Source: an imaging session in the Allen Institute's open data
# When the grating ends: a shared pause and a slow climb in the visual cortex of a resting mouse

In this mouse, the sharpest collective event in visual cortex came after the stimulus had gone. About 0.2 s after a striped pattern gave way to grey, activity dropped across two visual areas and at every depth examined. It rebounded within about a tenth of a second. If the screen then stayed blank, roughly a third of the neurons climbed, until the population was more active in front of nothing than it had been in front of the stripes.

The experiment was designed to ask how cortex reacts to a broken pattern, and some neurons did respond more to a rare stimulus. But a missing stimulus recruited about as many cells as the strongest altered one, and more as the gap went on. Over more than two thousand repeats of one grating, the fall at its end nearly tripled and the circuit ended up more responsive to it, although elapsed time may matter as much as repetition.

## The circuit and the experiment

Primary visual cortex (V1) receives the eye's signals through the thalamus and exchanges them with the neighbouring lateromedial area (LM). In both areas the upper layers talk mainly to other parts of cortex, while layer 5 also sends output to the rest of the brain.

Two-photon imaging followed 2,042 neurons, 1,063 in V1 and 979 in LM, for 73 minutes in one 108-day-old male. Each area was sampled at four depths, near 65, 185, 290 and 385 µm. These probably span the top of layer 2 to upper layer 5. "Deep" below means the lower two depths. Excitatory and inhibitory neurons alike carried jGCaMP8s, a fast calcium indicator, tethered to ribosomes to concentrate it in cell bodies. Activity is given as percent change in fluorescence (ΔF/F).

The mouse had no task, and may have seen these stimuli before. Full-screen drifting gratings appeared for 0.37 s, separated by 0.33 s of grey. In the main block of 27 minutes, one grating, the standard, appeared 2,134 times. Four kinds of oddball each replaced it 35 times: a grating turned by 45°, one turned by 90°, a static grating, and an omission. Mixed blocks before and after showed 14 drift directions, static gratings and blanks equally often. Later blocks included gratings shown back to back, the standard at irregular intervals, and a noise movie. Direction-specific responses began within about 0.1 s of onset at every depth, so the stimulus and imaging clocks agree.

The animal never settled into running. Its wheel moved faster than 1 cm/s only 2% of the time, in brief fidgets. What follows describes quiet wakefulness in this one mouse.

## 1. Two areas pause together when the pattern disappears

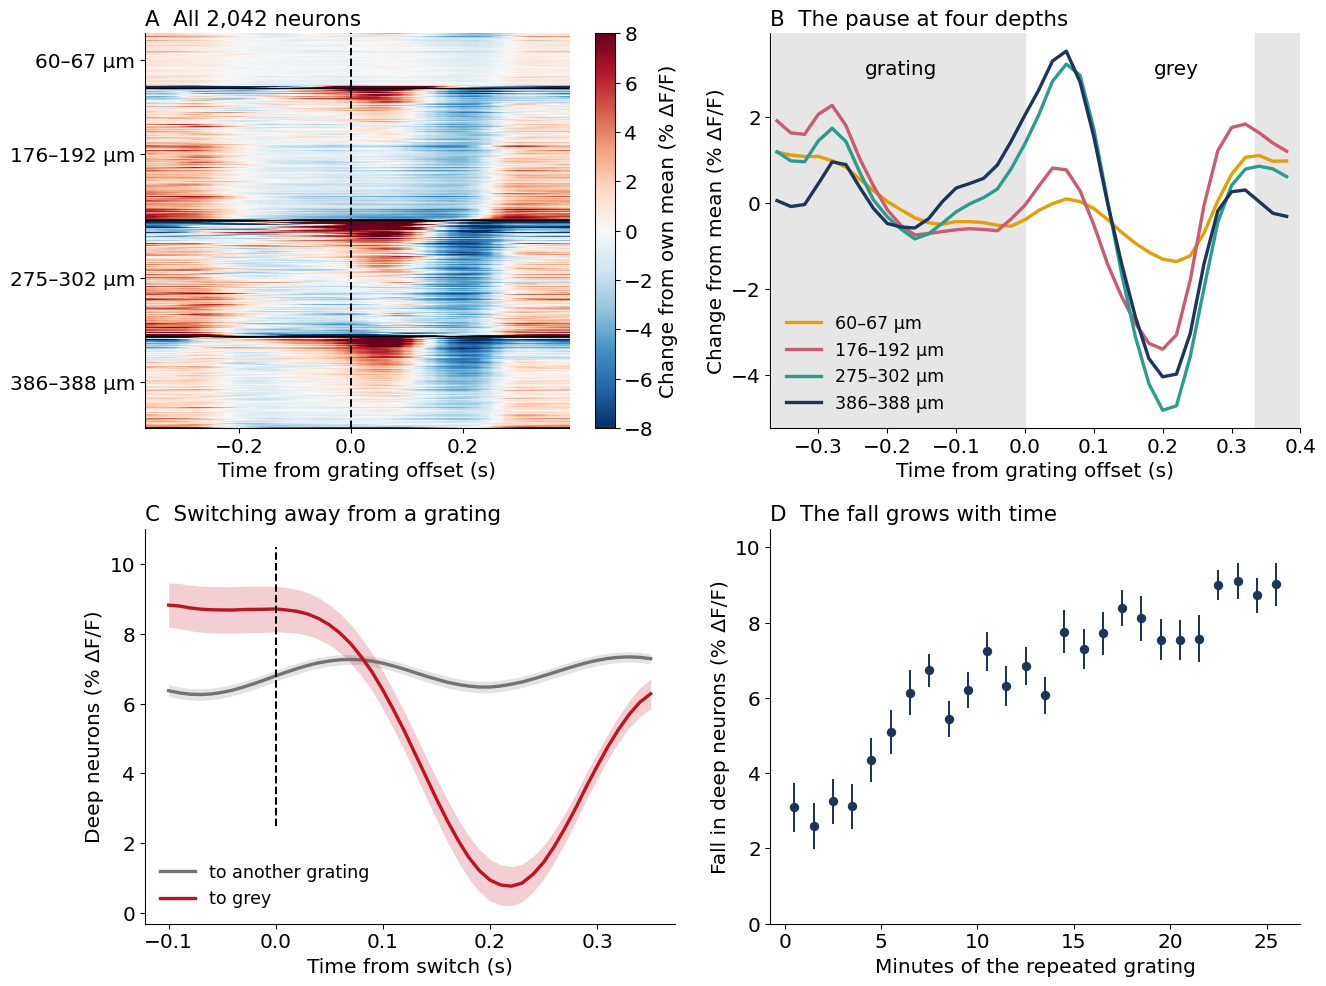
Deep activity built up through the second half of the standard, peaked about 0.06 s after it ended, and then fell (panels A and B). The trough came at 0.19 to 0.22 s in all eight imaged planes and lasted a little over 0.1 s. Between peak and trough, 76% of neurons fell significantly and 4% rose. At randomly chosen times, none did either. The fall was about 1% ΔF/F at the shallowest depth, 3% at the next, and 6 to 8% in deep neurons. The deep population fell on 89% of single trials, against 49% by chance. The size of the fall varied together in V1 and LM (correlation 0.69), but the two areas were just as tightly coupled at random moments.

The pause is more than driven cells returning to rest. Activity sank below its level in both the grating and the later grey, and 69% of the neurons that preferred grey also fell. Nor does just any change of picture cause it. At the time of the trough, deep activity was 6.5% when one grating had replaced another and 0.7% when grey had replaced it (panel C). The fall followed every drift direction and static gratings too, kept its timing when the rhythm was irregular, and was absent after an omitted grating.

Blinks, eye movements and wheel movements did not cluster at that moment. Stray screen light would have changed at once, without a delay and a rebound. Glow from surrounding tissue does contribute, but the fall was about twice as large in cell bodies as around them. It remained in 55% of neurons when all of the surrounding signal was removed.

Other work describes a visually evoked 3–5 Hz rhythm in mouse V1 that reduces responsiveness (Einstein and colleagues, 2017) and ties that rhythm to the loop between thalamus and cortex (Nestvogel and McCormick, 2022). The pause may be one cycle of it: visual drive is withdrawn, thalamus and cortex go quiet, and both rebound. No burst at offset seems necessary, since the pause in panel C came without one. In keeping with a resting rhythm, the fall was smaller around movements, 4.7% against 6.8%. The thalamus was not recorded, however, so this mechanism is a guess.

## 2. The fall nearly triples in half an hour

In deep neurons the fall measured 3.0% in the first three minutes of the repeated block and 8.7% in the last three (panel D above). It grew in all eight planes. Most of the growth came from a stronger late response to the grating, which lifted the peak from 6.4% to 10.4%. The trough also sank, from 3.4% to 1.7%.

Pupil size, an index of arousal, was similar at the two ends of the block, and trials with a small pupil showed the same growth. The resting brightness of these cells changed by less than 5%, and the focus drifted by less than 8 µm over the session.

The change was not confined to the repeated grating. Between the two mixed blocks the fall grew from 4.6% to 8.0%, with some increase for all 14 directions and the largest for the standard. It was already growing before the repetition began, from 3.2% to 5.6% within the six minutes of the first mixed block. Days of visual familiarity are known to strengthen 4–8 Hz oscillations and to synchronise V1 with LM (PMC10790627), and this could be an early stage of that process. A slow shift in brain state that the pupil does not report would fit equally well.

## 3. A third of the neurons climb during grey, and sooner after a rapidly repeated standard

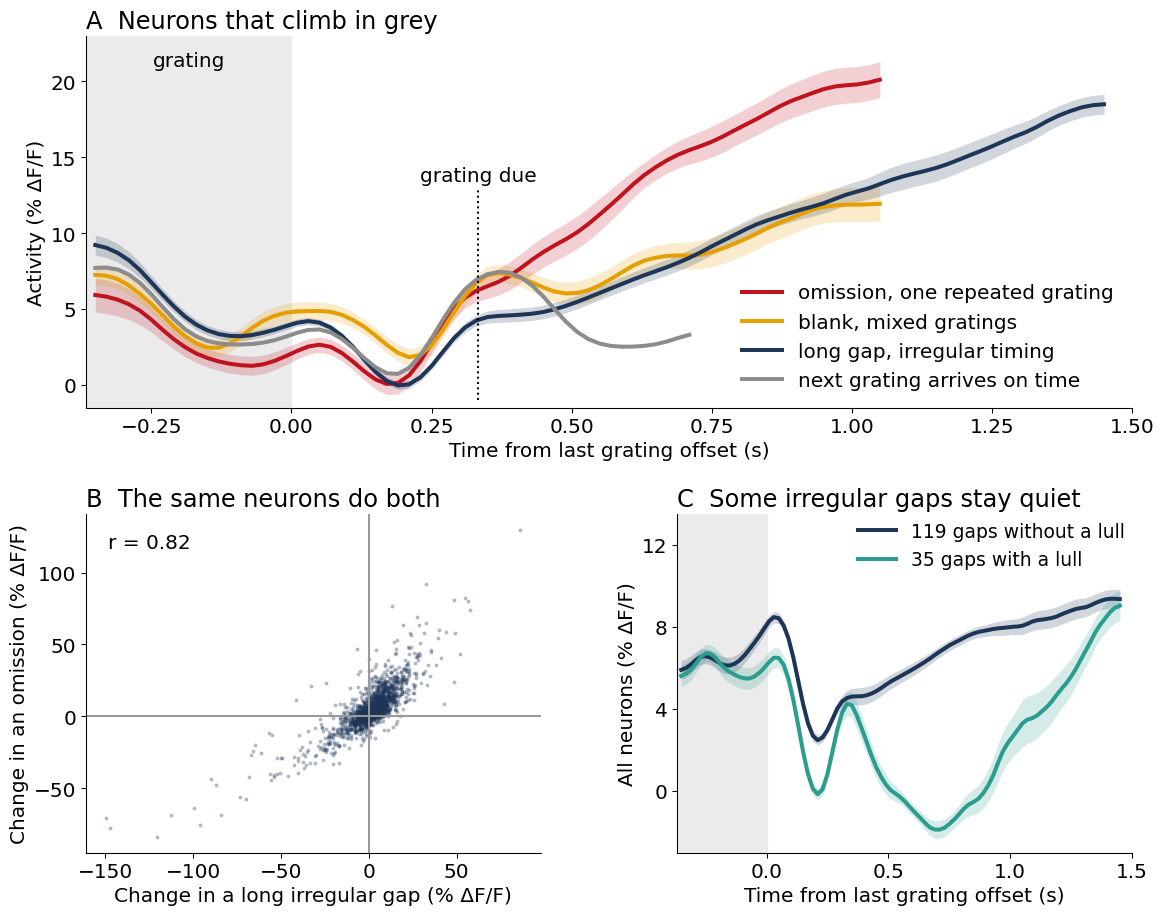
Full-screen gratings held down more neurons than they excited. Compared with a blank, the average drift direction raised activity in 14% of neurons and lowered it in 25%. During long gaps in the irregular block, 634 neurons (31%) became more active than they had been during the grating, while 16% showed the reverse. These climbing neurons were found at every depth in both areas. Most of them, 76%, were tuned to direction, and they tended to prefer something other than the grating that had just ended. They made up 11% of the cells preferring the standard and about 40% of those preferring the 90° grating.

An omission released this population. While the grating should have been on screen, activity rose in about a quarter of all neurons, as it did for the 90° oddball. Late in the gap it had risen in 42% and fallen in 13%, and mean activity reached 9.3%, against 5.2% during the standard. That might look like a dedicated signal for a missing event, but 80% of the neurons that climbed in ordinary long gaps also responded to omissions. Across all cells, the changes in the two situations correlated at 0.82 (panel B). The simplest account is that a grating suppresses the neurons it does not suit, and that they recover when it stays away. Other studies likewise find that visual cortex ramps through omissions without a distinct response to them (PMC12094227).

The timing, however, depended on context (panel A). With irregular intervals, the climb reached its halfway level 0.83 s after the grating ended. During an omission from the steady standard it reached that level at 0.54 s, some 0.3 s sooner (95% interval 0.2 to 0.4 s). The lead appeared in both areas. Between 0.5 and 0.9 s into the gap, these neurons averaged 14.5% during omissions and 8.1% during irregular gaps, at nearly identical pupil sizes. Irregular gaps that happened to follow two short intervals gave only 8.3%, so the last two intervals do not explain the difference.

Part of the lead arose because the climb sometimes stalled. In 23% of long irregular gaps, both areas rebounded from the pause and then sank into a deeper lull, which lasted until about 1.2 s after the grating (panel C). Activity rippled at roughly 3 to 4 Hz in these lulls, as if the resting rhythm had run on for several cycles. Lulls occurred in 27% of blanks among mixed gratings but only 6% of omissions. Without them the lead shrank to about 0.2 s.

None of this establishes that the cortex predicts when a grating is due. The mixed blocks had the same steady rhythm, yet their blanks gave only 8.7%. The irregular block came later in the session and was also slower, with gaps averaging 0.83 s against 0.33 s. A study that matched the average interval found nearly identical ramps under fixed and jittered timing (PMC13496207). The early climb may therefore need only rapid repetition of one pattern. My guess is that this weakens the particular inhibitory pathway the standard recruits, so that its targets escape sooner.

## 4. Repetition lowers the response quickly but leaves no lasting fatigue

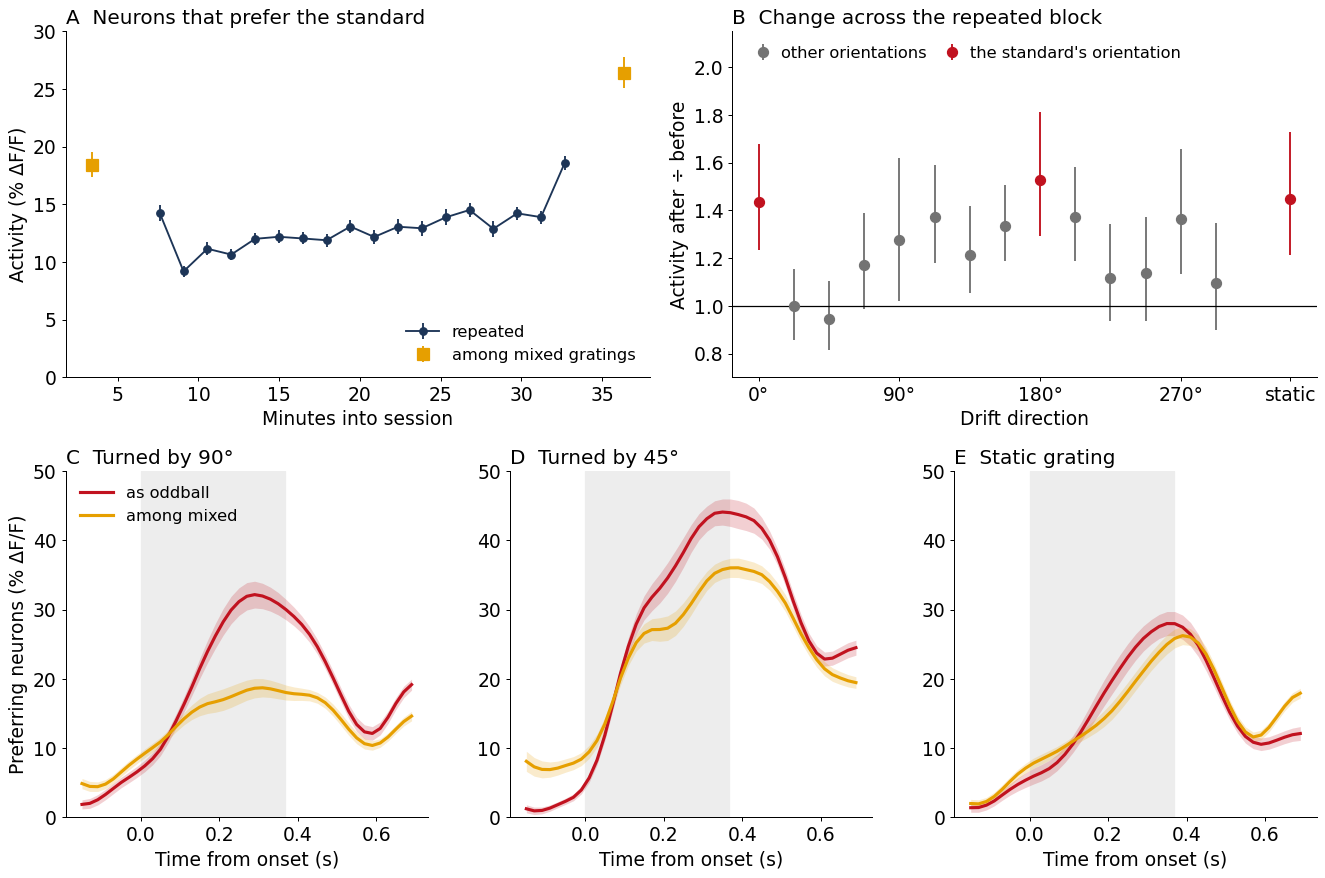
The 177 neurons that preferred the standard, identified in a separate block, adapted in both areas. Their activity during the repeated standard was 58% of that evoked by the same grating in the two mixed blocks, or about 70% of that in the first alone.

Their response reached its low point within about three minutes and then crept upward (panel A). On trials with a small pupil it rose from 9.3% early in the block to 15.0% at the end. When mixed gratings returned, the standard evoked 1.43 times the activity it had before the long exposure (95% interval 1.23 to 1.67). Cells picked before the exposure gained only about 1.2-fold.

Part of this gain was general. Neurons preferring other orientations gained 1.20-fold on average. Still, the three largest gains among 15 stimuli belonged to the three that shared the standard's orientation: the standard itself, its reverse at 1.53, and the static grating at 1.45 (panel B). Several unrelated directions reached about 1.37, and only one standard was tested, so this selectivity is tentative.

Two processes seem to overlap. A fast, reversible one, probably synaptic depression or recruited inhibition, holds down the response while the stimulus repeats. A slower one raises responsiveness, and may be the same process that enlarges the fall at offset. The well-studied potentiation of responses to familiar gratings is reported to emerge only after hours that include sleep (PMC8841555), so this gain within one session should not be equated with it.

## 5. Only the most different oddball is strongly amplified

The three altered gratings were equally rare, but the circuit did not treat them equally (panels C to E above). Neurons preferring the 90° grating were 1.56 times as active when it was an oddball as when it appeared among mixed gratings (95% interval 1.33 to 1.84). The gain was the same in V1 and LM. It held on trials with a small pupil, and remained 1.39 against the later, more responsive mixed block alone. The excess was clear from about 0.15 s after onset.

The 45° oddball gained only 1.22-fold, with no reliable difference between the areas. The static grating shared the standard's orientation and gained an insignificant 1.11-fold. None of the oddballs measurably dilated the pupil.

Electrical recordings in V1, reported in a preprint, place a similar excess at 150 to 230 ms and mainly in the upper layers (PMC10153128). The timing here agrees, but the depth does not: the 90° gain was 1.61 in the upper planes and 1.53 in the deep ones.

A general alarm for rare events would not distinguish so sharply among these stimuli. Nor did the gain need the rare grating itself: the 90° neurons were also about 1.5 times as active during omissions as during blanks among mixed gratings, while the 45° neurons were not. This fits a circuit in which the standard adapts neurons of similar preference and thereby relieves dissimilar neurons of competition. Feedback carrying an expectation about orientation could produce the same result. The 90° grating was also four times rarer as an oddball than in the mixed blocks, which by itself would leave its neurons less adapted.

## 6. Shared fluctuations follow depth, even across areas

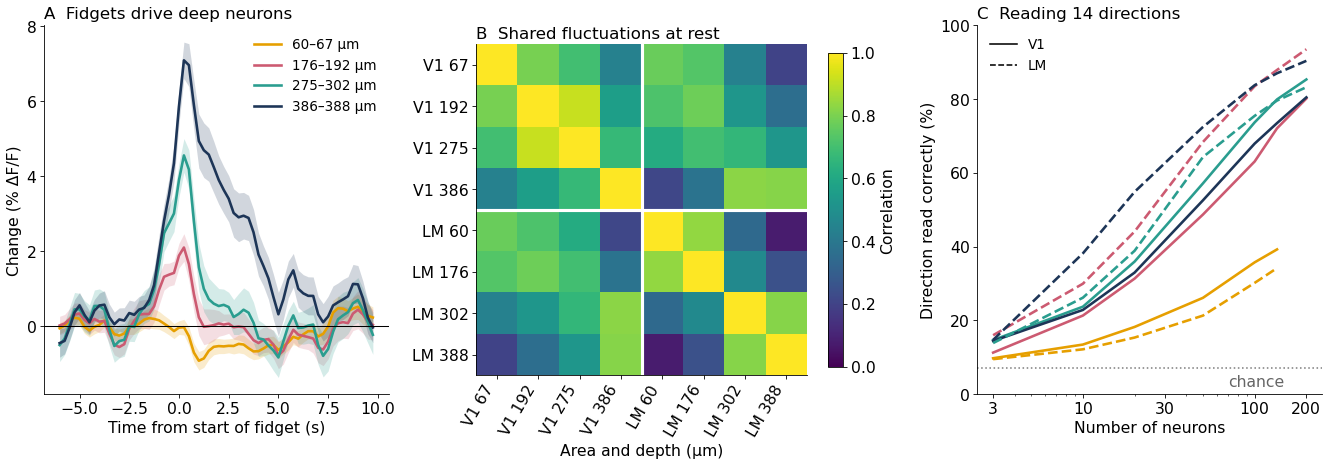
While the mouse sat still and the standard repeated, each local population waxed and waned from trial to trial. Populations at the same depth in V1 and LM did so together, with correlations of 0.66 to 0.82. Neighbouring depths within an area ranged from about 0.5 to 0.9. The top and bottom of a single area, only about 320 µm apart, correlated at 0.44 in V1 and 0.07 in LM (panel B). Removing all surrounding glow sharpened this contrast.

Movement separated the depths too (panel A). The mouse made 58 fidgets, during which its pupil typically widened by 38%. At the greatest depth, 63% of neurons became more active and 6% less. At the shallowest, 10% became more active and 38% less, although this dip averaged under 1% ΔF/F and was clear only in the grating blocks. The deep rise began in the second before the wheel turned. Twenty of the deepest neurons were enough to rank a moving second above a still one 93% of the time, against 81% for twenty of the shallowest.

Displacement of the brain is an unlikely explanation. In 110 pupil dilations without wheel movement, the deepest populations again rose and the shallowest fell, with a similar pattern across individual cells (correlation 0.63).

The two areas thus appear to share an upper and a lower mode of activity, blended at the middle depths. Connections between matching layers could produce this, as could thalamic and neuromodulatory inputs that reach both areas and act differently by depth. The recording cannot choose between them.

## 7. Direction is easy to read, except at the very top

Beneath these shared swings lay a precise code. Activity depended on drift direction in 80% of neurons. On held-out trials, 30 randomly chosen cells identified which of 14 directions had been shown 50% of the time, where chance is 7%. One hundred cells reached 78%, and 500 reached 96%. A readout learned before the long repetition was 99% correct afterwards, so the changes in gain left the code intact.

Fifty LM neurons were more informative than fifty V1 neurons at each of the lower three depths, giving 64 to 73% against 49 to 57% (panel C). At the shallowest depth they gave only 21% and 26%. Just 41% of those top neurons were tuned, against 86% below, and the gap persisted among cells with similar noise or event rates. They were not blind, since 83% responded reproducibly to the noise movie. They may need smaller or richer patterns than a full-screen grating, and some may be layer 1 interneurons.

Large calcium events were brief and infrequent. The median neuron produced 5.3 per minute, with a typical height of 74% ΔF/F and a width of about 0.2 s. The busiest tenth of the cells supplied only 23% of these events, so no small group dominated. Smaller events, probably including many single spikes, go uncounted.

Preferences were spatially intermingled. The similarity of two neurons' tuning stayed at a correlation of 0.02 to 0.03 from 20 µm to more than 300 µm apart. Their shared trial-to-trial variation declined only from 0.10 to 0.08. Touching neighbours were more alike in tuning, at 0.11, but cells stacked in different planes were not, which suggests optical mixing and gives no support to columns.

## What this circuit seems to do

In this resting mouse, a grating selects a minority of neurons and holds down a larger number, leaving a pattern that identifies its direction. Its disappearance quiets both areas, usually briefly and sometimes for a second, after which the suppressed neurons recover. The strength and speed of each step change over the session. Much of the response to a broken pattern can be understood as this cycle running after long repetition. The earlier climb during omissions is the result that most needs another test, with regular and irregular blocks matched in pace and reversed in order.

